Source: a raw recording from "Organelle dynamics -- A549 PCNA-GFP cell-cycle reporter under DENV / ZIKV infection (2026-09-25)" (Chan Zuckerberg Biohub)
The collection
Live A549 human lung adenocarcinoma cells, endogenously tagged with PCNA-GFP, were filmed uninfected (well C2), with dengue virus (C3) or with Zika virus (C4), both at MOI 5, with 33 fields per condition. It records organelle and cell-cycle dynamics under infection. Fields of one well can overlap and are not independent replicates.
This movie: Zika virus condition, well C4, 70,000 cells seeded per well. Left panel: PCNA-GFP fluorescence (white), a reporter of DNA replication foci in S phase. Right panel: label-free phase of the same field, one plane. No channel reports which cells are infected. 91 frames, 30 min apart, from 3 h to 48 h after infection; virus was added before filming began. 0.227 µm per pixel. Fluorescence is the archive's projection, which may not span the cells' whole depth, reduced in size and shown at fixed contrast with gamma 0.55; the brightest parts can saturate. Bleaching, drift and focus are uncorrected. The archive's virtual stains and nuclear tracking are not shown.
Question the movie can be used to ask: how do PCNA signal and pattern, cell division, cell shape and cell number behave over time in a Zika-exposed well, compared with the uninfected and dengue wells?

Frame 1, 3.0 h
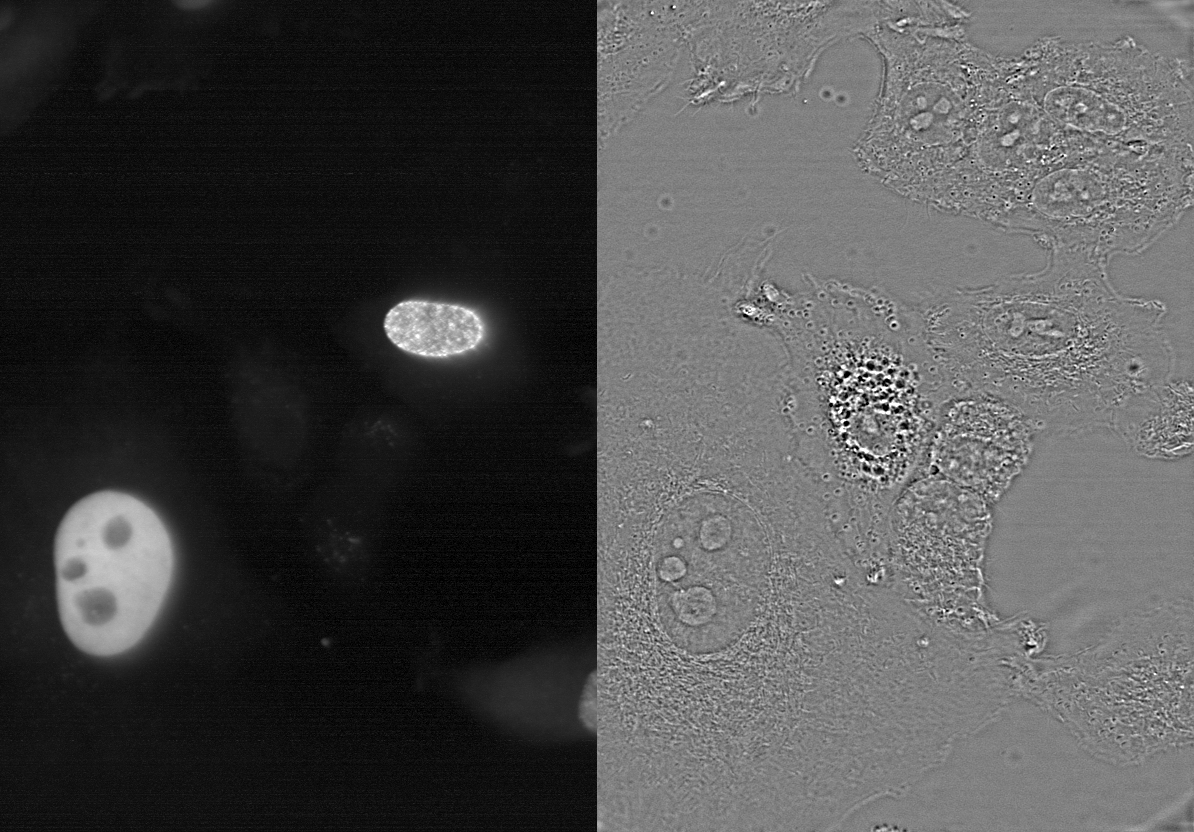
These are A549 lung carcinoma cells spread on a surface, each with PCNA tagged at its own gene. PCNA is the sliding clamp that holds DNA polymerases on DNA. It is diffuse in the nucleus in G1 and G2 but concentrates at replication sites in S phase, so its pattern reports cell-cycle position. Zika virus replicates its RNA on remodelled ER membranes in the cytoplasm; the experiment asks whether infection alters replication, division, shape or survival.

At 3 h, one cell is replicating DNA: its oval nucleus is packed with PCNA foci, with many along the rim, suggesting mid S phase. A very large, flat neighbour holds smooth PCNA excluded from its nucleoli, so it is outside S phase; its huge nucleus is probably polyploid. Most other nuclei, including the four clustered cells, are nearly dark, so they express little tagged PCNA or lack the tag, and their cycle stage cannot be read. Faint specks in two small adjoining cells may be autofluorescent vesicles rather than replication foci.

One cell is crowded with dark perinuclear granules, perhaps lipid droplets or vacuoles. Such granules cannot identify infection, and at this early time the remaining cells are attached and spread, with no rounding or mitosis.

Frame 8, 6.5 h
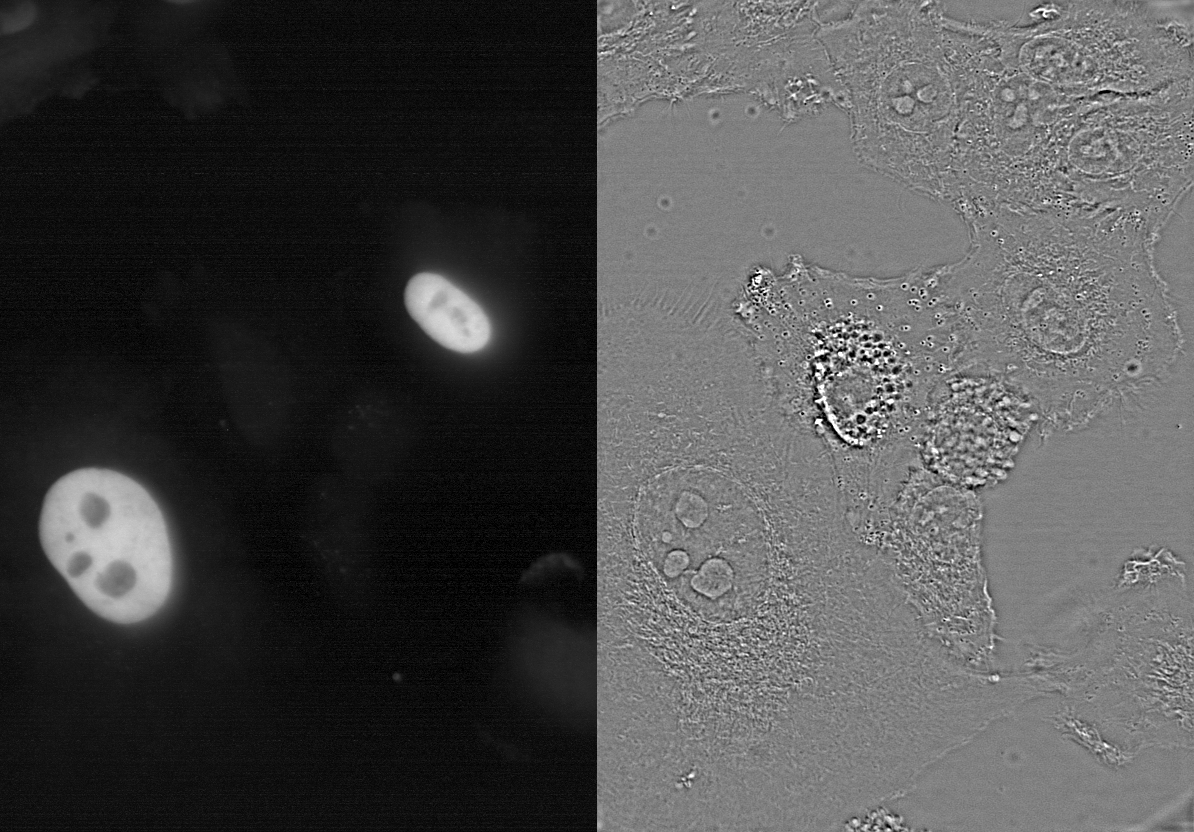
The replicating cell finishes copying its genome and enters G2. Its many fine, partly rim-associated PCNA foci coarsen by 4 h and become fewer, large, bright clusters by 5 to 5.5 h, the pattern expected of late S phase, when clustered late-replicating heterochromatin is copied. By 6 h nearly all the clusters have gone, leaving a few tiny foci, and by 6.5 h PCNA is smooth and excluded from nucleoli. The switch takes about 30 min, probably as the last forks terminate and PCNA is unloaded from DNA into the nucleoplasm. If this cell is infected, the virus has not stopped it completing S phase.

The giant cell keeps smooth PCNA, so it has not started replicating; G1, G2 or arrest all remain possible.

The upper of the two small adjoining cells contracts into a compact, knobbly mass while its partner elongates. This could be retraction or early damage; without condensed chromosomes it is not evidence of mitosis.

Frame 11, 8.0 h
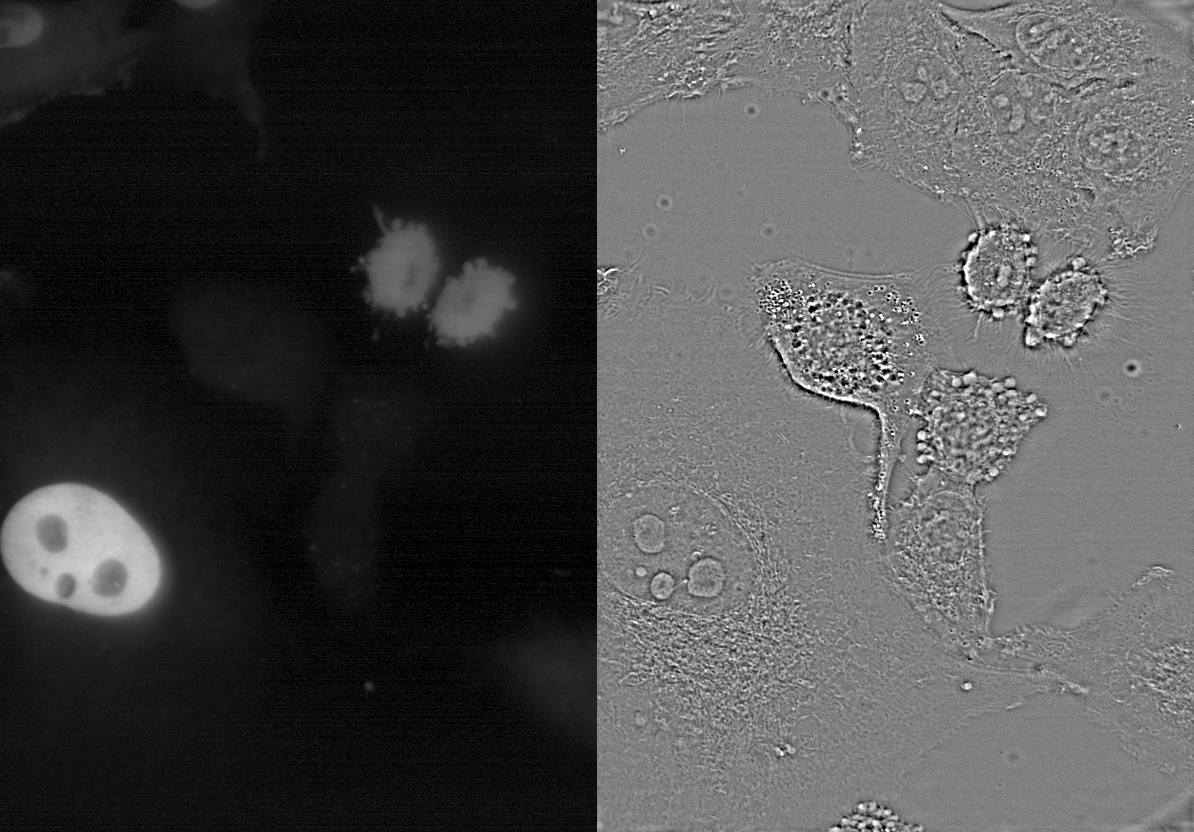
The former S-phase cell enters mitosis and divides. PCNA is still nuclear at 7 h, but by 7.5 h it fills the contracted cell at lower intensity, so the nuclear envelope has broken down and diluted the nuclear pool into the cytoplasm. Fine retraction fibres mark where the cell had been spread. By 8 h two similar-sized, rounded daughters lie side by side. PCNA still fills both, with darker central patches that are probably condensed chromatin, so import into new nuclei has not clearly resumed. Their blebs fit the cortical contractility of cytokinesis; their even pairing argues against apoptotic fragmentation.

With foci gone by about 6.5 h, G2 lasted only around an hour, short for a human cell line unless faint late foci were missed. Infected or not, this cell passed the G2/M transition.

The granule-rich cell draws in its side, leaving a thin tail. The single nucleus it showed at 7.5 h, with a clear rim and nucleolus, can no longer be made out at 8 h, so it may be rounding for mitosis rather than simply retracting its rear. The knobbly cell now blebs prominently without dividing, while the giant cell's PCNA stays smooth.

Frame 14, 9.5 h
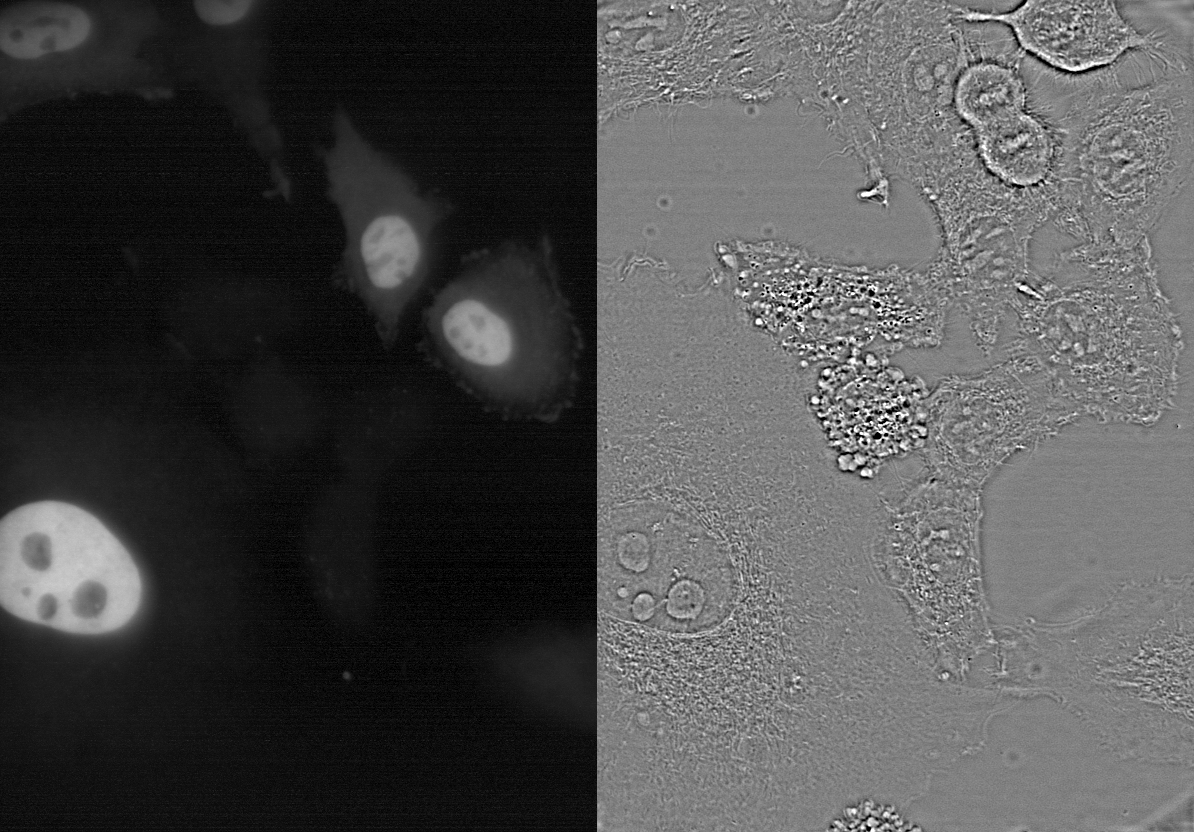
The two daughters leave mitosis and enter G1. By 8.5 h each has rebuilt a nuclear envelope and imported PCNA into a small, lobed nucleus, although some remains in the cytoplasm. By 9.5 h the nuclei are smoother and show dark, probably nucleolar, regions, while blebbing subsides as the cells reattach and flatten. No replication foci are visible.

The granule-rich cell divides too. It had a single nucleus until 7.5 h, and by 8.5 h it is two round, blebbing bodies of similar size, each with a share of the granules; at 9 h a thin bridge still joins them, as expected late in cytokinesis. One spreads again while the other keeps blebbing.

Another division is under way in the upper cluster. A cell with almost no visible PCNA forms a rounded hourglass by 9.5 h, with a dense chromatin-like bar in each half, as expected for late anaphase or telophase with a cleavage furrow. Its neighbour contracts, leaving retraction fibres, and may be rounding for mitosis.

The knobbly cell flattens by 9 h, so its earlier blebbing was reversible and the suggestion of damage is weakened. The giant cell remains outside S phase.

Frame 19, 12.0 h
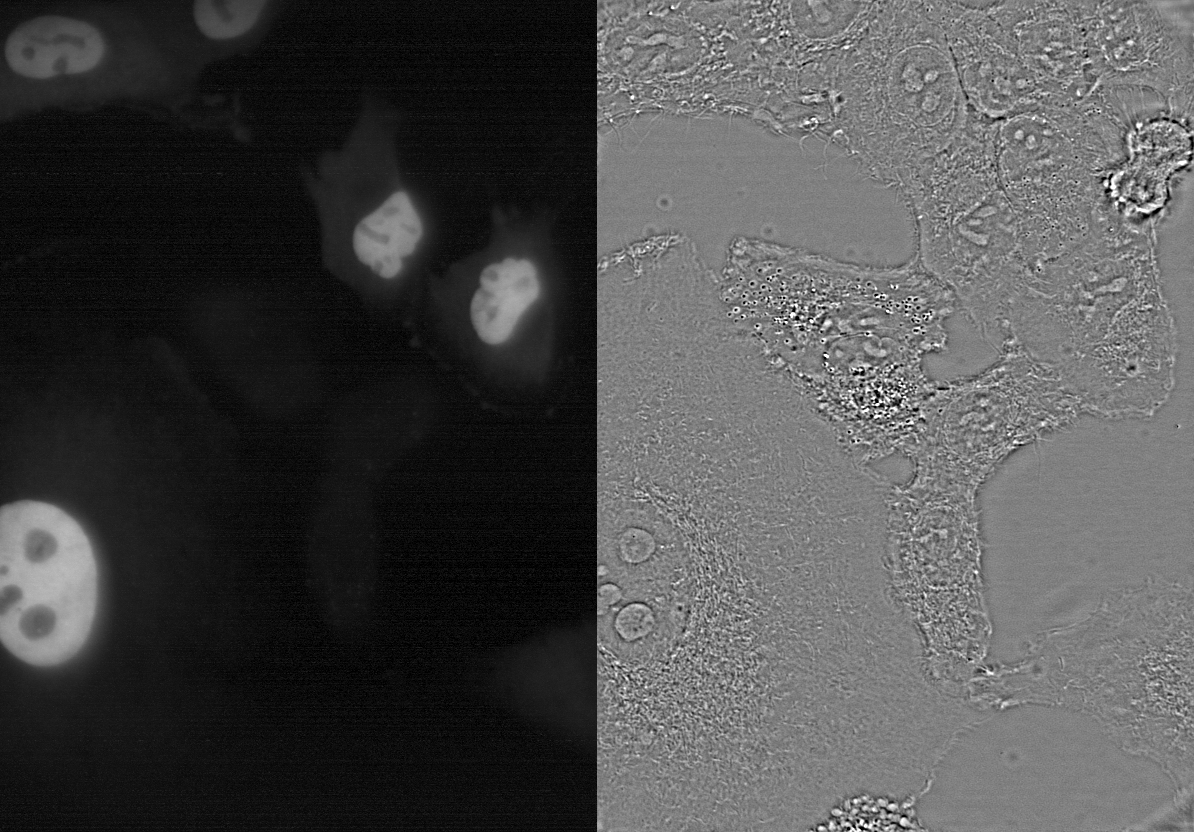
Cells that rounded earlier complete mitosis and spread again, and another cell probably divides. The hourglass has resolved by 10 h. Its contracted neighbour pinches into two bodies at 10 h, and by 10.5 h two small nuclei lie on either side of a new border, so it divided as well. Small interphase nuclei now sit in a crowded epithelial-like patch, although I cannot pair every daughter. At the patch's edge, a cell retracts at 11.5 h and is a rounded, blebby doublet with retraction fibres by 12 h. That fits cytokinesis, with metaphase missed between frames, but chromosomes are not clear enough to exclude early death.

The blebbing granule-filled daughter spreads by 10.5 h and settles against its sister. Their two nuclei lie close together, with most granules pushed to the far sides, so the pair has re-entered interphase with its inherited granules roughly shared.

The two PCNA-bright daughters remain in G1: PCNA becomes more strongly nuclear without forming foci, probably through continued import and synthesis. Their nuclei become lobed, perhaps from cytoskeletal forces or irregular envelope reassembly. The giant nucleus still does not replicate. Zika exposure has not visibly blocked proliferation by 12 h.

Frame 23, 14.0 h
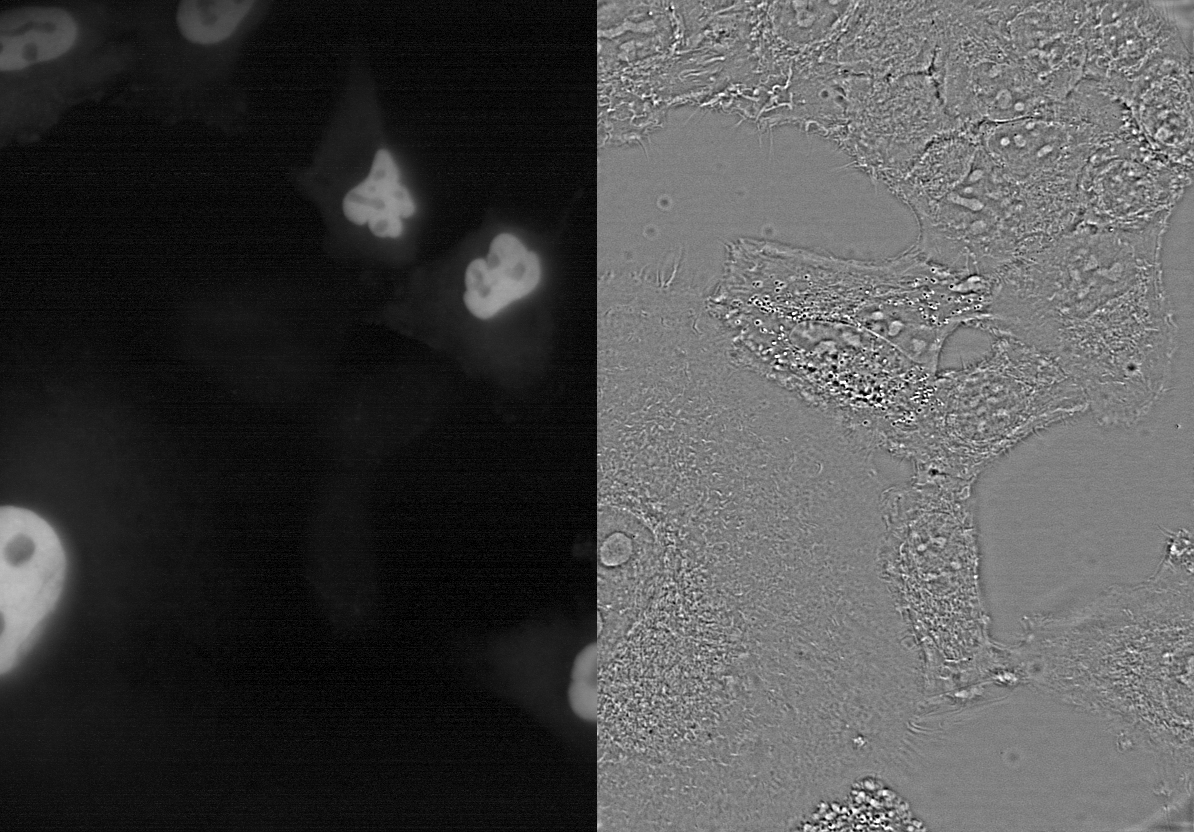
Cells in the epithelial-like patch keep dividing. The blebby doublet at its edge spreads into adjoining flat cells from 12.5 h, which supports cytokinesis and argues against early death. Another cell with little visible PCNA rounds by 13.5 h, with a central band suggesting a metaphase plate. By 14 h flat cells meet there along a dark new-looking cleft, so it probably separated its chromosomes and divided within one frame interval.

The two PCNA-bright daughters show no replication foci about six hours after division, consistent with continuing G1. Their nuclei stay deeply lobed, so the shape is not just a brief stage of nuclear reassembly.

A thin border now separates the two nuclei among the granules, as expected for two sister cells that have finished abscission. The giant nucleus keeps smooth PCNA but tapers and shows faint creases, probably from cytoskeletal pulling as it shifts out of view.

A vesicle-filled, blebby cell at the field's lower margin occupies a broader area by 14 h, so it is slowly spreading in rather than rounding up to die.

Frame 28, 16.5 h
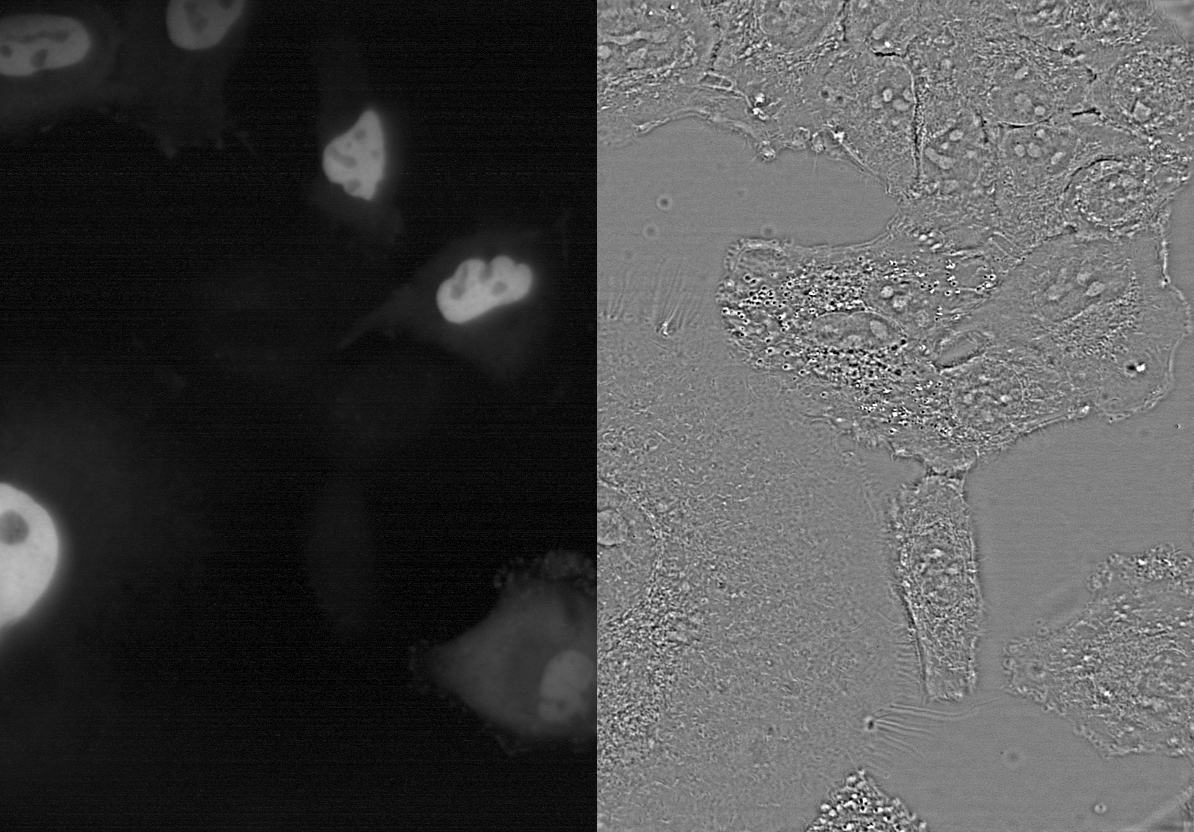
A PCNA-bright cell at the field's right margin passes through mitosis. Its PCNA is nuclear at 14 and 14.5 h, but the cell withdraws to the edge by 15 h, leaving retraction fibres. By 15.5 h the visible body is rounded and blebby, with PCNA throughout, as expected after nuclear envelope breakdown. A blebby cell spreads back in by 16 h, and by 16.5 h PCNA is higher in a smooth nucleus than in the still-bright cytoplasm, so import has resumed but is incomplete. This is probably one daughter entering G1. The sister may lie outside the field, so exit without division cannot be excluded, but flattening argues against death.

The two earlier daughters show no replication foci 8.5 h after division, consistent with continuing G1. The upper nucleus has become less lobed, so its deformation is partly reversible. The giant nucleus still shows smooth PCNA as it slides farther out of view.

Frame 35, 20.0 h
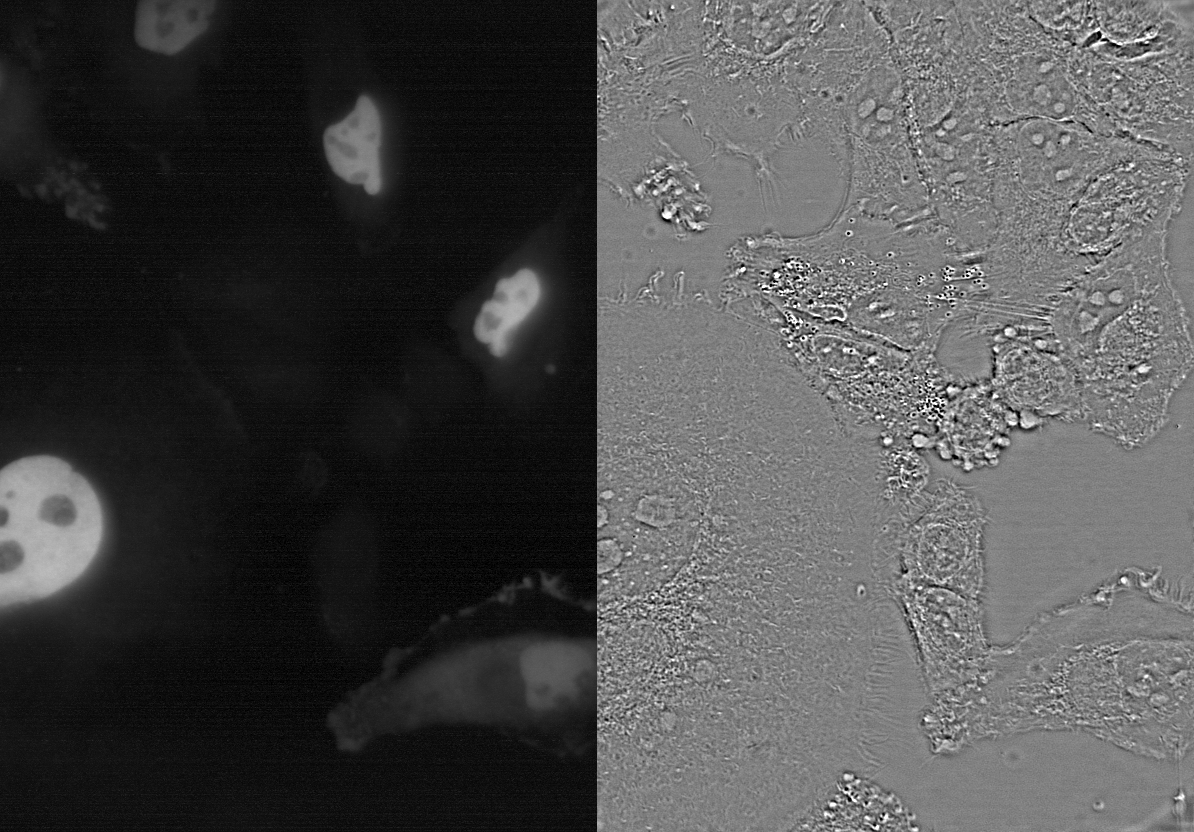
Two more cells with little visible PCNA divide, so Zika exposure has still not stopped proliferation in this field. The elongated cell below the cluster contracts by 17.5 h and forms a rounded hourglass at 18 h, as expected for cytokinesis. By 19 h it is two flat, adjoining daughters. A cell beside the granule-rich pair rounds into a sphere at 19.5 h and becomes two blebby bodies by 20 h, probably by cleavage. It leaves a gap as it withdraws from its neighbours.

The PCNA-bright marginal cell spreads and extends a long protrusion, yet keeps abundant cytoplasmic PCNA four hours after mitosis. Uninfected daughters in the same experiment also hold cytoplasmic PCNA for hours after division, so slow import or a cytoplasmic pool of tagged protein is enough to explain it; no viral effect is needed.

The earlier daughters remain free of foci at 12 h after division. In an uninfected field, daughters formed foci 6 to 11 h after division, so this G1 is already somewhat long. The giant nucleus moves back into view, rounded and smooth, so its tapering was reversible.

A blebby, faintly fluorescent mass appears near the upper-left cells by 19.5 h; ruffling protrusion or dying-cell fragments are both possible.

